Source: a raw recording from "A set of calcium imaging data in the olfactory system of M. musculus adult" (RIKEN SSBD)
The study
In vivo two-photon GCaMP imaging of sensory neuron cell bodies, their axon terminals in glomeruli, and mitral/tufted cell dendrites and cell bodies. The collection was made to compare activity during nasal airflow (natural breathing, artificial sniffing or continuous flow) and during odors at several dilutions.

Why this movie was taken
It is one recording of many, not chosen for what it shows. It films olfactory bulb glomeruli (mitral/tufted cell dendrites, inferred) in a living mouse; the GCaMP variant is not recorded. Odor: benzaldehyde 1:2000 (inferred from the file label), with artificial sniffing at one cycle per 0.6 s (inferred). Stimulus times are not recorded; onset at about 43 s is inferred from other trials, and the end is unknown. Both panels show the same 497 x 24 µm strip. Top: fluorescence in gray, fixed contrast. Bottom: dF/F against the mean of 36-41 s, blurred by 4 µm; black no change, red +30%, yellow +80%, white +150% or more, blue -25%, cyan -50%. Frames are 0.106 s apart, each the mean of 3 scans, covering 36.0 to 63.9 s of a 70 s recording. Detector offset is not subtracted; motion and bleaching are not corrected.

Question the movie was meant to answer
Does fluorescence change along the strip around the time of the odor, where, in which direction and for how long, and does it follow the sniff cycle?

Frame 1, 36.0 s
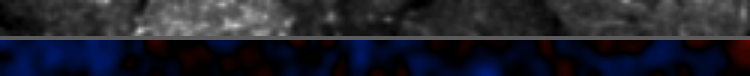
The strip probably cuts through several glomeruli of the olfactory bulb, the neuropil balls where axons of sensory neurons expressing the same odorant receptor converge onto the apical dendrite tufts of mitral and tufted cells. The brightest one spans about 100 µm and is flanked by a dimmer one on one side. On its other side, a dark gap with a few bright puncta, probably periglomerular tissue or vessels with stray processes, separates it from two more glomeruli. GCaMP, inferred to be in the dendrites, reports calcium that enters through glutamate receptors and voltage-gated channels when sensory axons excite the tuft. Periglomerular and short axon cells can curb this drive, so calcium may also fall. Each sniff carries air over the epithelium, and in other work sensory neurons respond to airflow itself as well as to odor. Benzaldehyde should therefore reveal which tufts are excited or suppressed, and whether they follow the 0.6 s cycle.

The tufts are now at rest before the inferred odor onset. Changes are weak and patchy, mostly slight decreases, and no glomerulus rises as a unit. The mild dip in the glomerulus beside the brightest one could be a sniff phase or noise, which one frame cannot separate. Brightness differences between glomeruli probably reflect indicator expression as much as resting calcium.

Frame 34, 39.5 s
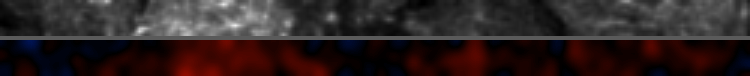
The tufts are still without odor, by the inferred timing, but every one of them is following the artificial sniff: dendritic calcium rises and falls once per 0.60 s, by about 4-6% either side of baseline. Air drawn over the epithelium probably drives this. In other work sensory axons and mitral and tufted cells lock to the sniff in the GCaMP signal too [PMC7378796], and sensory neurons respond to airflow itself as well as to odor.

The glomeruli do not peak quite together. The dim neighbour of the brightest tuft leads, the dim tuft across the gap follows by about 0.04 s, and the brightest and fibrous tufts come about 0.1 s after the leader, nearly in step with each other. Receptor-specific sensitivity to the airflow probably sets these small offsets, and they argue against whole-field motion or a general brightness shift, though slight focus changes paced by the sniff remain possible. Slower drifts under the rhythm stay near 5%, such as the fibrous region's low cycles around 38.6-39.2 s. An odor response must therefore exceed roughly 10% or break this rhythm.

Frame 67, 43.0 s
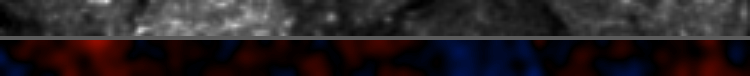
The tufts keep following the sniff at rest, and no odor response is evident yet. The brightest glomerulus rises and falls by about 6% each 0.60 s, peaking near 8-10% and dipping below baseline between sniffs, with no net rise across cycles. The other glomeruli repeat the same small phase offsets as before, the flanking neighbour leading and the fibrous region last, so each tuft probably keeps a fixed delay behind the airflow.

The dim tuft across the puncta-filled gap is the exception to this steadiness. It peaks near 8% at 41.8 s, then its whole cycle sinks, so that from about 42.3 s even its crests stay below baseline and a trough reaches about -11% near 42.7 s. Weaker sensory drive on those sniffs or periglomerular inhibition could cause this sag, but a small focus shift is also possible in so dim a glomerulus. It precedes the inferred onset, so it is not evidence of odor suppression.

The flanking neighbour drifts up only about 2-3%, too little to count as recruitment.

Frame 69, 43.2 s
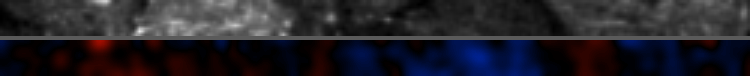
The tufts show no clear odor response in this 0.2 s, which is too short to expect one. Even if the valve opened at the inferred 43 s, odor must still reach the nose, be drawn in by a sniff and pass through the sensory neurons' slow cAMP transduction before glutamate reaches the dendrites.

The dim glomerulus stays below baseline in all three frames, ending near -7%. Because its sag began before the inferred onset, it more likely continues the resting decline, perhaps through reduced sensory drive or periglomerular inhibition, than reports benzaldehyde. The adjoining puncta-filled gap also dips slightly at 43.2 s, so a slight focus shift remains possible.

The brightest glomerulus crests faintly at 43.1 s, about when its resting rhythm predicts, and starts to ease at 43.2 s as the far fibrous one also turns down. These changes fit the ordinary airflow-driven ripple, so the odor has probably not yet reached the dendrites.

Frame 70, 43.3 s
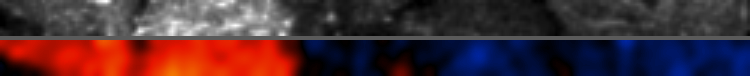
Two neighbouring glomeruli are now excited within a single 0.1 s step. GCaMP in the brightest glomerulus and its dim flanking neighbour jumps from near baseline to about 30-35%, several times the resting sniff ripple. The fibres brighten in place and the rise stops sharply at the puncta-filled gap, so motion is a poor explanation. Sensory axons probably released glutamate nearly synchronously, depolarizing the mitral and tufted dendrites and opening NMDA receptors and voltage-gated calcium channels. External tufted cells and gap junctions may help recruit each whole tuft.

A band at the border between the two rises less, consistent with two separate units, probably fed by different receptors that both respond to benzaldehyde. The brightest tuft rises just when its resting rhythm should be near a trough, so this is not an ordinary sniff peak made larger. Raised airflow alone is also an unlikely cause: in a trial of the same strip it lifted all these tufts within about 0.2 s, whereas only two respond here.

The dim glomerulus and the fibrous region sit about 5-9% below baseline, no deeper than their usual troughs between sniffs, so lateral inhibition is not yet needed.

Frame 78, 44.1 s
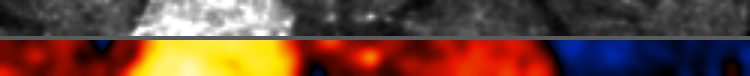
The glomeruli now diverge in timing, so the tufts are not sharing one common signal. Dendritic GCaMP in the brightest glomerulus climbs to about 95-100% by 43.5 s and holds there to 44.1 s, about as long as a whole sniff cycle, while its flanking neighbour peaks near 40% at 43.4 s and falls to about 13%, with one patch slipping under baseline. Sustained sensory input probably maintains the first, perhaps helped by slow indicator decay; the second's transience suggests brief input or rapid periglomerular inhibition.

The dim glomerulus across the gap joins about 0.2 s late, reaches nearly 20% at 43.6 s, sags to about 10% by 43.9 s, then climbs to about 30% by 44.1 s. Its earlier dip was therefore not lasting odor suppression. Weaker or slower receptor drive could explain the delay, and the second rise is probably the next sniff. A punctum in the gap also strengthens from about 20% to nearly 50% while the brightest glomerulus is steady, so it is probably an active process or small cell rather than only scattered light.

The fibrous region stays about 3-14% below baseline through 44.1 s and barely crests near 43.8 s, when its resting rhythm should have carried it above baseline. Losing that sniff peak while its neighbours are strongly excited makes lateral inhibition plausible, though weaker or delayed sensory drive would look similar.

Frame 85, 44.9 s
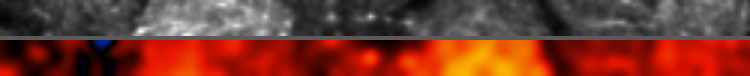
The excitation is shifting between glomeruli: the brightest tuft loses calcium while the dim one across the gap gains it. GCaMP in the brightest falls from roughly 95% to about 40% by 44.5 s, rebounds to just over 50% at 44.7 s, then drops to about 30%. Sensory neuron adaptation or periglomerular inhibition, including presynaptic inhibition of their terminals, could weaken its drive; in other work, GABA from periglomerular and short axon cells can act on the sensory terminals [PMC6565375]. The dim tuft climbs in steps to about 55%, probably summing successive inputs that indicator decay does not fully clear. A bright punctum in the gap stays raised throughout, further evidence of a separate active process.

The fibrous glomerulus leaves its dip, rises near 44.3 s, sinks almost to baseline at 44.7 s and rises higher at 44.9 s. This weakens my reading of lasting lateral inhibition. The roughly 0.6 s spacing, with similar steps in the dim tuft, matches the rhythm all tufts showed at rest, so sniffs probably still pace the input, with odor now making each pulse larger.

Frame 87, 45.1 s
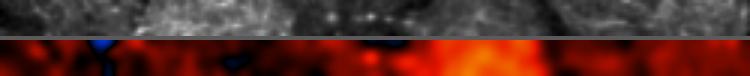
The tufts are all losing calcium together, but from very different levels, as expected if a sniff's burst of sensory input has just ended. The brightest glomerulus collapses from about 30% to near baseline in 0.2 s, with one patch slightly under it that is too small to call suppression. The dim tuft across the gap eases from about 60% to roughly 45%, and the fibrous glomerulus loses about half its modest rise. The flanking neighbour, already low and patchy, barely changes, which argues against general dimming.

The fast fall in the brightest tuft shows that calcium and GCaMP can clear quickly there, so slow indicator decay probably contributed less to its earlier plateau than I suggested. By the same reasoning, the dim tuft's retained calcium may reflect continuing or longer-lasting input, though its cells may also clear calcium more slowly. The fall of the fibrous glomerulus after its 44.9 s rise fits sniff pacing, but adaptation or periglomerular inhibition could also end these responses.

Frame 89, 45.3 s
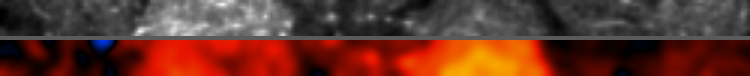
The brightest tuft is re-excited from near baseline, so its collapse at 45.1 s was a trough between bursts rather than the end of its response. GCaMP rises across its whole width at 45.2 s and reaches just under 30% by 45.3 s, while the dim tuft across the gap climbs from about 42% to 55%, more in its core. The two probably received a fresh volley of glutamate close together, the dim one adding it to calcium not yet cleared. This comes about 0.6 s after the brightest tuft's rebound at 44.7 s, which strengthens the case for sniff pacing. Its peak is well below the first, consistent with receptor adaptation or presynaptic inhibition of the sensory terminals.

The flanking neighbour stays near baseline with small dips, so its brief first response is not repeated here, and even the sniff ripple it showed at rest is hard to see. The fibrous glomerulus sinks to about 5-10% as the others rise, arguing against a whole-field brightness change. At rest it crested almost together with the brightest tuft, so its sniff phase has probably shifted, although inhibition from its active neighbours could also contribute.

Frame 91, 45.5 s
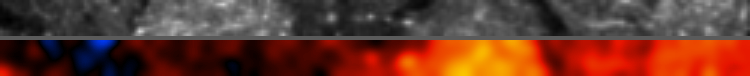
The tufts are now taking turns within the sniff: the brightest is switching off as the fibrous one at the far end switches on. GCaMP in the brightest falls from just under 30% to near baseline in 0.2 s, while the fibrous region climbs from about 5-10% to roughly 30-40%. Opposite changes rule out a shared brightness shift.

The fibrous region has now risen near 44.3, 44.9 and 45.5 s, the expected 0.6 s spacing, and it lags the brightest tuft's recent peaks by about 0.2 s. At rest the two crested within about 0.03 s of each other, so odor has pulled them apart in the sniff cycle. In a trial of the same strip with raised airflow alone they stayed together, which makes odor the more likely cause. Stronger or faster receptor drive probably advances one tuft while slower drive delays the other. The dip of the fibrous region at 45.3 s was therefore more likely a trough between sniffs than inhibition from neighbours. Its outer part pulses more strongly than the rest, but at nearly the same time.

The dim tuft stays near 55%, as summed input or slow clearance would produce. The flanking neighbour remains unrecruited, with patchy dips.

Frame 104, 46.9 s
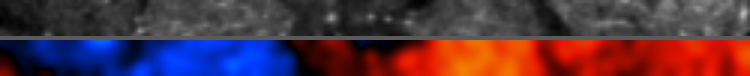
The brightest tuft and its flanking neighbour shift from excitation to suppression, while the other glomeruli stay active. The brightest tuft steps down with each cycle: GCaMP returns to about 5% at 45.9 s and just below baseline at 46.5 s, with deeper troughs between, reaching roughly -20% at 46.9 s. It still pulses strongly, so sensory volleys probably keep arriving while periglomerular or short axon inhibition grows or the drive adapts. The neighbour sinks more steadily, to about -13%, so its patchy dips now look like suppression of the unit. It has also lost the sniff ripple it showed at rest, which points to a loss of airflow-driven input, perhaps through presynaptic inhibition or unresponsive sensory neurons. Bleaching is unlikely to act this fast in only two units, though a small focus shift remains possible.

The residual peaks at 45.9 and 46.5 s continue the 0.6 s series from 45.3 s, and the fibrous region still follows 0.2-0.3 s later, near 46.1 and 46.8 s. This strongly supports sniff locking with glomerulus-specific phase. The dim tuft swings between about 36 and 60%, with troughs at 45.7 and 46.4 s and another beginning at 46.9 s, so its calcium clears faster than my last note implied and each sniff probably renews it.

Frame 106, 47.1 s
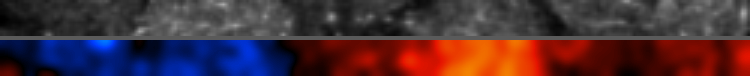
The brightest tuft is partly released from its suppression, so sensory drive probably still reaches it on each sniff beneath the inhibition. Its GCaMP recovers in two steps from about -22% to roughly -13% by 47.1 s, when the 0.6 s series predicts its next peak. This fast recovery rules out bleaching as the main cause of the trough. Even so, the tuft stays below the levels reached at 45.9 and 46.5 s, so the slower decline continues, through adaptation, periglomerular inhibition or both. The flanking neighbour stays near -13% without any such recovery, so sniff-driven input probably does not reach its dendrites.

The fibrous region falls from about 25-30% to 10-15% as the brightest tuft recovers, entering its own trough and keeping the phase lag seen in earlier cycles. The dim tuft eases to about 40% at 47.0 s and starts back up to about 45% at 47.1 s, the turning point of its own sniff cycle.

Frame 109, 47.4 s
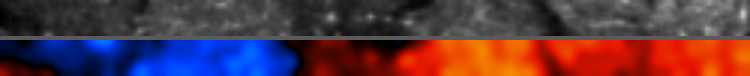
The tufts pass through another sniff cycle in sequence: the brightest sinks back into suppression as the fibrous region is excited. GCaMP in the brightest holds near -15% at 47.2 s, then falls across its width to about -23% by 47.4 s, roughly 0.6 s after its last trough began. Its partial recovery was therefore probably a brief sniff-driven volley, too weak to overcome inhibition or replace lost resting drive. The flanking neighbour stays near -12% and does not follow this fall, so a shared inhibitory pulse or focus shift is less likely.

The fibrous region climbs from 10-15% to about 30-35%, near its predicted 47.3 s peak. Its outer part pulses higher and crests one frame earlier here, but over several cycles the two parts differ by only about 0.02-0.03 s, much as they did at rest, so timing gives little support for two glomeruli. The dim tuft crests slightly above 50% around 47.2-47.3 s, between the other two, so the three active tufts occupy different moments of the sniff.

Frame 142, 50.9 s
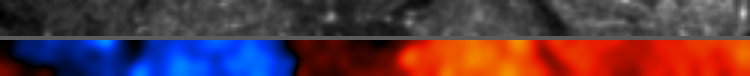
The glomeruli have settled into a divided state in which benzaldehyde probably keeps two regions pulsing with each sniff while two neighbouring tufts stay suppressed. The fibrous region swings between about 13-20% and 30-40% every 0.6 s, more than at rest, and the dim tuft ripples between about 40 and 55%. Their excitation is therefore renewed on each sniff rather than held steady. The brightest tuft sits near -25% with a ripple less than half its resting size, and the flanking neighbour stays near -13% with almost none.

Suppression that levels off for over 3 s beside continuing excitation argues against bleaching. Shrunken ripples suggest that the suppressed tufts have lost airflow-driven input, which presynaptic inhibition of their sensory terminals or adapted sensory neurons could cause; direct inhibition of the dendrites could add to it.

The sniff phases stay shifted from rest: the brightest tuft crests about 0.1 s earlier, the fibrous region about 0.1 s later, and the dim tuft slightly later, so their order within the sniff persists well after the first response. The gap's faint rise is too diffuse to assign to particular cells.

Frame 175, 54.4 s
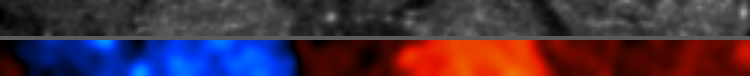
The fibrous region is losing some of its excitation over several sniffs, while the dim tuft wavers and the brightest tuft stays suppressed. GCaMP in the fibrous region still pulses every 0.6 s, but its peaks shrink from about 30% to 20-25% and its troughs from about 15% to under 10%. The calcium reached on each sniff is therefore falling, though far from lost.

The dim tuft sinks from nearly 50% to about 30% at 53.0 s, climbs back to about 45% by 53.9 s and ends near 40%. A swing that lasts over a second is slower than the sniff, so fluctuating inhibition or sensory drive probably rides on its sniff-paced input. The brightest tuft holds near -25 to -29%, with small sniff ripples still peaking earlier in the cycle than at rest, and its flanking neighbour remains near -13%. Continued pulsing with these odor-shifted phases makes a simple end of the odor less likely. Adaptation of the fibrous region's sensory neurons fits the slow decline, and in other work habituation of glomeruli after 30 s of odor arose mainly in the sensory neurons [PMC4585128]; growing presynaptic inhibition could add to it.

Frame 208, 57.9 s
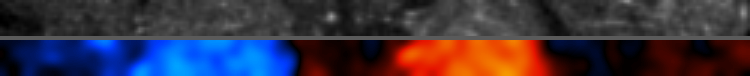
The fibrous region is excited more strongly for about a second: GCaMP climbs from about 12-15% at 55.0 s to 30-35% near 55.7 s, with hardly any trough between the two sniffs. The dim tuft rises with it, from about 30-35% to 50%. Just then the brightest tuft loses its last sniff ripple and steps from about -26% to -31%, which argues against a general brightness shift. Sensory drive has probably changed at this moment, strengthening in two tufts and failing in a third. My account of the fibrous region's decline as steadily shrinking responses was therefore too simple.

The end of the odor is one possible cause. Raised airflow in a separate trial of the same strip lifted the tufts for about 12 s, and the same duration here would end near 55.4 s. A change in inhibition or airflow could look similar, since no valve record tells.

After this the fibrous region keeps pulsing, now slightly earlier in the sniff, while its level falls; its value near baseline at 57.9 s is a trough, reached after a peak of about 12-23% at 57.5 s. The dim tuft stays near 40-45%. The brightest tuft stays flat at about -31% and its neighbour near -13%, as expected if neither now receives airflow-driven input.

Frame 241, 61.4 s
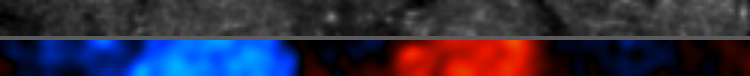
The dim tuft is now losing its sustained excitation: GCaMP falls from about 40-45% to 22-28%, mostly after 59.9 s. This tuft cleared calcium faster between earlier sniffs, so the slow decline probably reflects shrinking sensory input through receptor adaptation or presynaptic inhibition of the sensory terminals. Gradual odor washout could look the same. The edge beside the puncta-filled gap falls less than the interior, so dendrites within this tuft may lose drive unevenly.

The fibrous region still pulses with each sniff, but around a lower level: its peaks reach about 8-18% and its troughs return to baseline or just below. The pulses are now about as large as at rest and crest only about 0.06 s later than they did then, so the tuft seems to be settling back toward its airflow-driven rhythm. It has lost the odor-raised level rather than its sensory drive.

The brightest tuft remains near -31% with no sniff ripple, and its neighbour near -13% with almost none. If odor has ended, their suppression has not yet lifted; lasting presynaptic inhibition or silent sensory neurons would remove both the level and the rhythm, which bleaching of a still-driven tuft would not.

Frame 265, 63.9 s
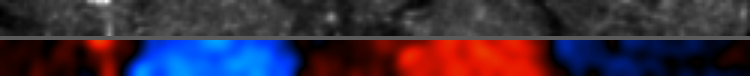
The flanking neighbour is released from its long suppression while the brightest tuft beside it stays near -30%, so the two recover on separate courses. From about 61.6 s the neighbour's GCaMP climbs from -13% to about 8% above baseline, and a small 0.6 s ripple returns with it at the phase this tuft had at rest. Airflow-driven sensory input therefore probably reaches its dendrites again, as inhibition weakens or its sensory neurons recover. At its edge near the brightest tuft, a bright spot and a thin process that were visible at rest strengthen again, the spot from about -26% to 30%. This could be a juxtaglomerular cell or dendrite; some juxtaglomerular cells respond to the end of an odor [PMC3578271]. Nearby structures hold their places, so sideways motion is not the cause, though a small focus change cannot be fully excluded.

The brightest tuft shows almost no ripple, so its input or its dendrites are still held down. The fibrous region keeps pulsing every 0.6 s, from just below baseline to about 8-14%, much as it did before odor. The dim tuft swings from about 40% at 62.1 s to 21% at 62.4 s, then ripples around 30-35%, so it is still being driven well above rest. The return of resting-like rhythms fits odor having ended, but does not prove it.

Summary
Each glomerulus gathers sensory axons that share a receptor onto mitral and tufted dendrites, where excitation raises calcium and local inhibition can curb it. Before odor (36-43 s) every tuft already followed the 0.6 s sniff with a ripple of about 4-6% either side of baseline, probably driven by airflow. At 43.3 s the brightest glomerulus and its flanking neighbour were excited within one 0.1 s step. The neighbour's response was brief, while the brightest reached about 100% for half a second. The dim tuft across the gap joined about 0.2 s later and built to about 55%; the fibrous region followed from 44.3 s in pulses.

By 46.9 s the first pair was suppressed while the other two stayed excited. The neighbour had lost its sniff ripple by then; the brightest tuft's shrank and vanished near 55.3 s, when it settled near -31%. The fibrous region pulsed throughout, strongly until about 57 s and then near its resting size. The dim tuft stayed raised to the end, at about 30%. From 61.6 s the neighbour recovered its level and some of its ripple. Adaptation and periglomerular inhibition probably shaped these courses.

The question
Yes for the change and the sniff following; partly for the cause. Fluorescence changes at 43.3 s with place-specific direction and duration: the brightest tuft is up for about 2.5 s, then below baseline to the end; its neighbour is up for about 2 s, then near -13% until 61.6 s; the dim tuft is up for 20 s; the fibrous region for about 14-16 s.

All tufts follow the sniff at rest. During the response the fibrous and dim tufts keep following it, the fibrous pulses growing to about 8-12% either side. The brightest tuft follows it until about 55.3 s, its neighbour hardly until 61.6 s. In a companion trial with raised airflow alone, every tuft of this strip rose together, kept its ripple and showed no such suppression, which supports benzaldehyde as the cause of the selective pattern. Without valve records its onset and end remain inferred.

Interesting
The brightest tuft switches from strong excitation to lasting suppression, and both suppressed tufts lose their sniff ripple as well as their level. That suggests lost sensory input, through presynaptic inhibition or silent sensory neurons, more than dendritic inhibition alone. Bleaching is a poor explanation, because at the end of the airflow trial no tuft was on average much more than about 12% down. I am confident of the switch, less so of its cause; sensory-terminal imaging with local GABA receptor block would separate the options.

Odor rearranges the tufts within the sniff. At rest the brightest and fibrous tufts crest within about 0.03 s of each other; during the response the brightest advances and the fibrous region is delayed, each by about 0.1 s, giving a lag near 0.2 s. Raised airflow alone leaves them together. Receptor-specific timing could thus encode odor by sniff phase. I am fairly confident of the shift in this one trial, though the brightest tuft's steep early decline may exaggerate its advance; repeated trials at several dilutions would test it.

Something changes near 55.3 s: the fibrous and dim tufts rise for about a second, the brightest loses its last ripple and the fibrous phase moves back toward rest. Raised airflow acted for about 12 s in the companion trial, and the same duration here would end then, so this may be odor offset. Confidence is low; a valve record would decide it.

